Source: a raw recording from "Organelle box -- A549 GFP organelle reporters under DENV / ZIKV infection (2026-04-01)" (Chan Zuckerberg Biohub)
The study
Live A549 human lung adenocarcinoma cells, each well carrying one GFP-tagged organelle marker, were imaged in 3D every 6 h on a spinning-disk confocal, either uninfected or infected with Dengue or Zika virus.

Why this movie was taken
It is one of 18 uninfected fields (wells A1 and A2) with the SEC61B marker, filmed as the comparison for the Dengue (18) and Zika (17) fields. No virus was added here. It was not selected for any event and may be uneventful. Left panel: GFP-SEC61B, marking endoplasmic reticulum, shown as a maximum projection that may not span the full cell depth, with gamma 0.7; the brightest parts can saturate. Right panel: label-free phase of the same field, one plane, reconstructed from brightfield. Scale 0.352 µm per pixel. There are four frames, at 0, 6, 12 and 18 h after the first. Cells can move, divide or detach unseen between frames. No correction for bleaching, drift or focus was added. No nuclear or membrane channel is shown. Fields of one well may overlap and are not independent replicates.

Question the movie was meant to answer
Without virus, what do the SEC61B signal, cell shape and cell number look like over 18 h, and does anything change?

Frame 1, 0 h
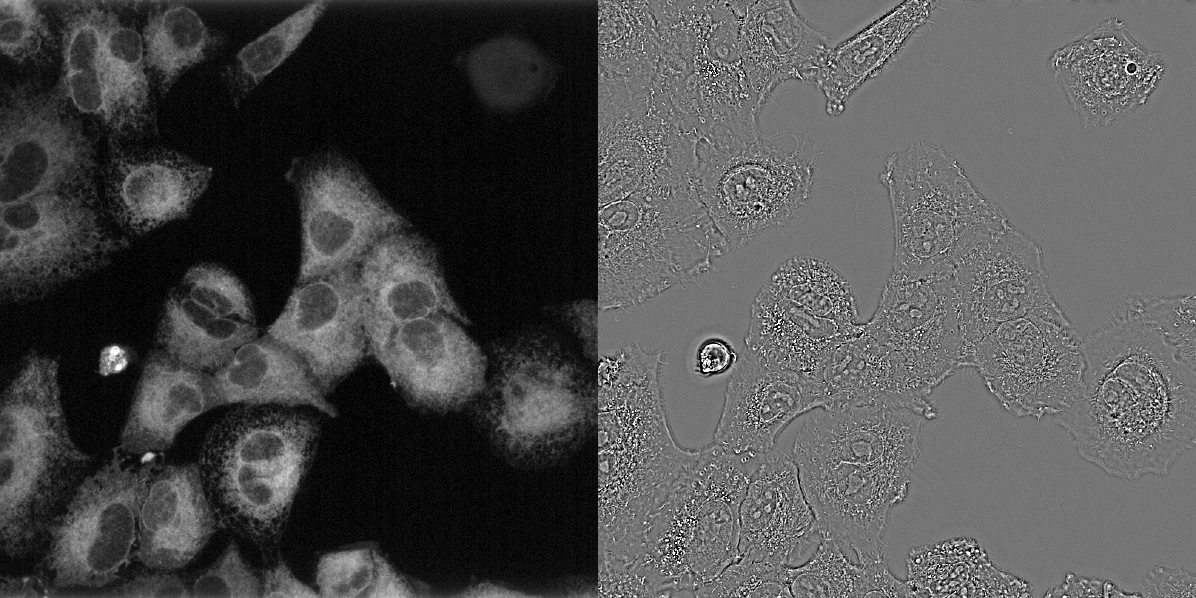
These A549 cells are lung epithelial tumour cells growing as a subconfluent sheet that covers a little under two thirds of the field, with islands joined edge to edge and bare substrate still open for spreading and division. SEC61B is a subunit of the Sec61 translocon, the channel through which nascent secretory and membrane proteins enter the ER, so the GFP tag reports where ER membrane lies. Dengue and Zika viruses are known to build their replication sites from this membrane. This uninfected field therefore asks how much the ER, cell shape and cell number vary without virus.

At the start, the ER looks intact and continuous with the nuclear envelope: SEC61B outlines nuclei as thin rims, is dense around them, and loosens into a lacy network at the margins of flatter cells. Dark nuclear interiors fit exclusion of a membrane protein. Expression is uneven. One isolated cell that is well spread in phase carries only a faint, diffuse signal with no clear rim or lace, so it probably expresses little tagged protein, and autofluorescence may supply part of the glow.

Some cells hold two nuclei, including the one just below the central island and a large, well-spread cell to its right. On the island's flank, two nuclei face each other across a cleft free of SEC61B, which suggests two tightly apposed cells, possibly recent daughters. No cell is clearly in mitosis. One small, compact, very bright body, also refractile in phase, is probably a dying cell or its remnant, so some death occurs without added virus.

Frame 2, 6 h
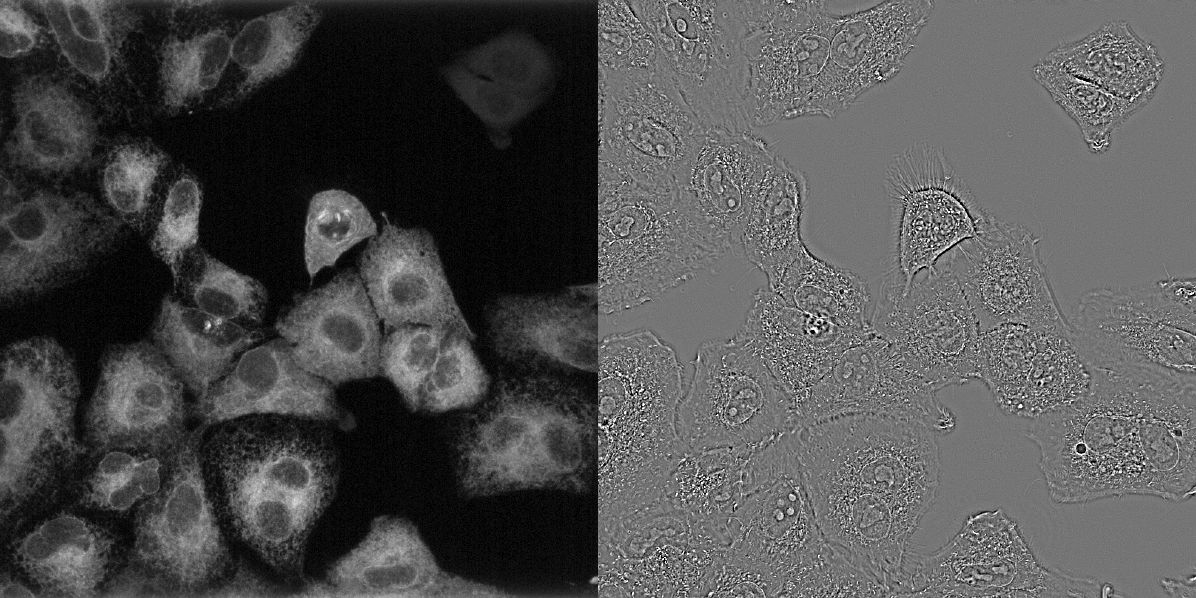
Division is now visible in the central island, and the sheet keeps growing: cells cover about 71% of the field, up from 63%. The cell at the island's tip is probably in mitosis. It has shrunk from about 1,270 to 540 µm² of substrate, leaving a fringe of retraction fibres. Its nucleoli and smooth nuclear rim are gone, and SEC61B is brighter and more uniform around a ragged dark centre, with a few intense strands at its border. That fits nuclear envelope breakdown: in other human cells the mitotic spindle sits in a membrane-free zone with ER packed densely around it (PMC9066052). The strands may be ER sheets at the spindle or around stray chromosomes; no DNA or spindle marker can say. Stress is a weaker alternative.

At the island's lower right, one nucleus of about 175 µm² has been replaced by two of about 90 and 110 µm², side by side with a line between their cells, so that cell has probably just divided. The isolated low-expressing cell probably divided too: phase shows a straight boundary splitting it, and both halves are equally faint, as expected if daughters share its protein pool.

The cleft on the island's flank now clearly separates two cells, each with one nucleus. Bright, refractile granules sit on or in the lower one, hiding part of its elongated nucleus, and the nearby dying body is gone, so it may have engulfed the remnant. The cell below the island remains binucleate, with no boundary between its nuclei, arguing against recently separated daughters.

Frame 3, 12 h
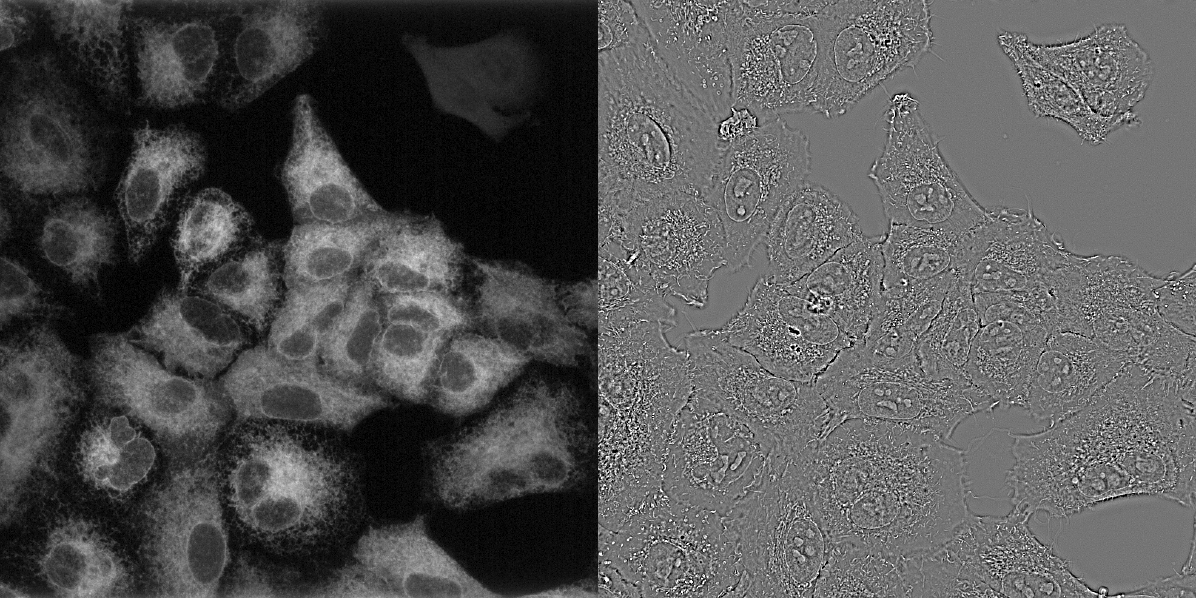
Division has now run through the central island. Its mitotic tip cell, the newly divided pair and two other neighbours have given way to eight cells' worth of nuclei, most ringed by a SEC61B rim. One cell shows two small profiles joined by a neck, which are probably lobes of a single nucleus. Most of the nuclei measure roughly 105 to 140 µm², against about 170 µm² for the four the island began with. Four cells becoming eight fits each having divided once and rebuilt its nuclear envelope from ER, although lineages cannot be traced across the gaps and migration may contribute. The tip now carries a well-attached, elongated cell with an ordinary nucleus and ER, and a similar cell lies just behind it. These are probably the two daughters, which favours mitosis over death for the earlier contraction.

The island has also joined its neighbour on the right along a broad front, and cells now cover about 81% of the field. The faint pair remains equally dim and adherent, supporting inherited low expression.

Between the two flank cells, the refractile granules persist but their bright GFP spots are gone. If they were engulfed, the GFP may have been quenched or degraded in acidic lysosomes; loss of loose debris would look the same. The cell below the island is still binucleate.

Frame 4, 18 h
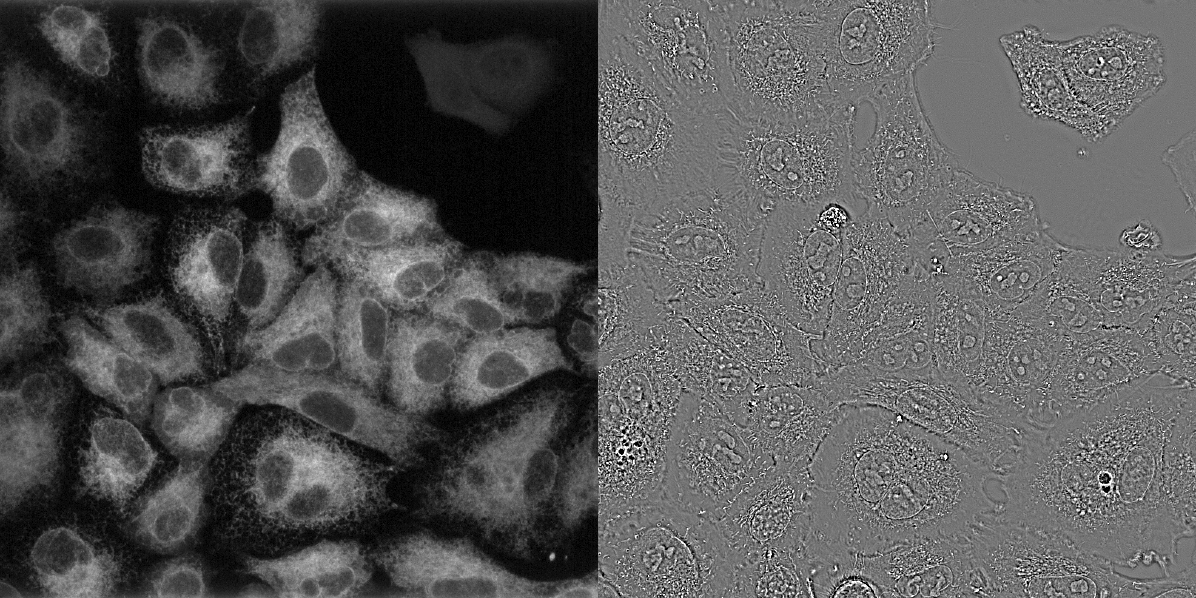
The sheet is closing its gaps, and division has moved from the island to the cells beside it. The former tip cell has broadened, moved its nucleus forward and met the cells above and to its left, and the openings around the lower binucleate cell have nearly closed; cells now cover almost 90% of the field. The island still holds eight nuclei, but farther apart and larger, with a median near 150 µm² against about 125 µm² at 12 h, consistent with post-mitotic cells growing and flattening. The necked pair of profiles now reads as one large, deeply notched nucleus lined by SEC61B.

At lower left, the cell with one large oval nucleus of about 210 µm² has given way to two compact cells with smaller nuclei, lined up end to end, probably new daughters. Another cell above them may also have divided, since two small cells now stand in its place. At the lower edge, a rounded cell with a fringe of retraction fibres is probably entering or in mitosis, but the field cuts it off.

SEC61B still rims nuclei and thins to lace at spread margins, with no lasting focal ER accumulation in attached cells. The binucleate cell remains undivided, and the faint pair stays faint.

Two crumpled, refractile bodies at cell edges carry no clear SEC61B signal of their own, so they could be membrane ruffles rather than dead cells; small SEC61B-bright specks at lower right are probably debris. Without virus, then, crowding and cell shape changed far more than ER organisation.

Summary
A549 cells maintain a continuous ER while growing, dividing and migrating as an epithelial sheet. At 0 h the sheet is open, with islands separated by bare substrate, and SEC61B rims the nuclei, is dense around them and thins to lace at flat margins. By 6 h the island's tip cell is probably in mitosis: it has contracted onto retraction fibres, lost its smooth nuclear rim and nucleoli, and packed its ER around a ragged dark centre. Its lower-right neighbour and a dim, isolated cell have each probably become two daughters. By 12 h the island's four original nuclei have become eight smaller ones, most with SEC61B rims, as if each cell divided once; lineages cannot be traced and migration may contribute. A spread cell at the tip, with another behind it, favours mitosis over death. By 18 h these cells have spread and their nuclei look larger, the gaps around the island have closed, and division continues at lower left. One dying body at 0 h is the only fairly clear death.

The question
Partly answered. SEC61B keeps the same layout in attached interphase cells in all four frames, and its mean signal over SEC61B-positive area varies by only about 4%; the striking departure is the reorganised ER of the mitotic tip cell (6 h). Expression differs strongly between cells, and the dim pair stays dim. Shape and crowding change most: cells cover about 63, 71, 81 and nearly 90% of the field at 0, 6, 12 and 18 h. Nuclear profiles rise from about 30 to about 40, counting edge-cut and paired nuclei. This is an eye count that combines division with migration across the field edge. Six-hour gaps hide most mitoses and deaths, projection can hide local ER changes, and one field cannot represent the control population or show what either virus would alter.

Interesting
1. The large cell below the island keeps two nuclei for 18 h without dividing, and a large cell to its right appears to do the same. I am fairly confident of the first and less so of the second. Failed cytokinesis or fusion could explain them. Arrest is possible, but 18 h may be shorter than one cell cycle. A membrane dye, a FUCCI reporter and longer filming at short intervals would test this.

2. Several nuclei are deeply notched or lobed, with SEC61B lining the clefts, including one at lower left at 6 and 12 h and one in the former cluster at 18 h. The shape is fairly clear, but its cause is not: tumour-cell lamina defects, crowding or imperfect nuclear reassembly are possible. DNA and lamin A/B1 imaging in full 3D, with division histories, could separate these.

3. A bright dying body vanishes by 6 h, when a nearby cell carries refractile granules with GFP spots; the spots are gone by 12 h. Engulfment and lysosomal quenching are possible, but confidence is low because the debris could lie on top or have drifted. Lysosome and pH-sensitive dyes with z-stacks every few minutes would test it.

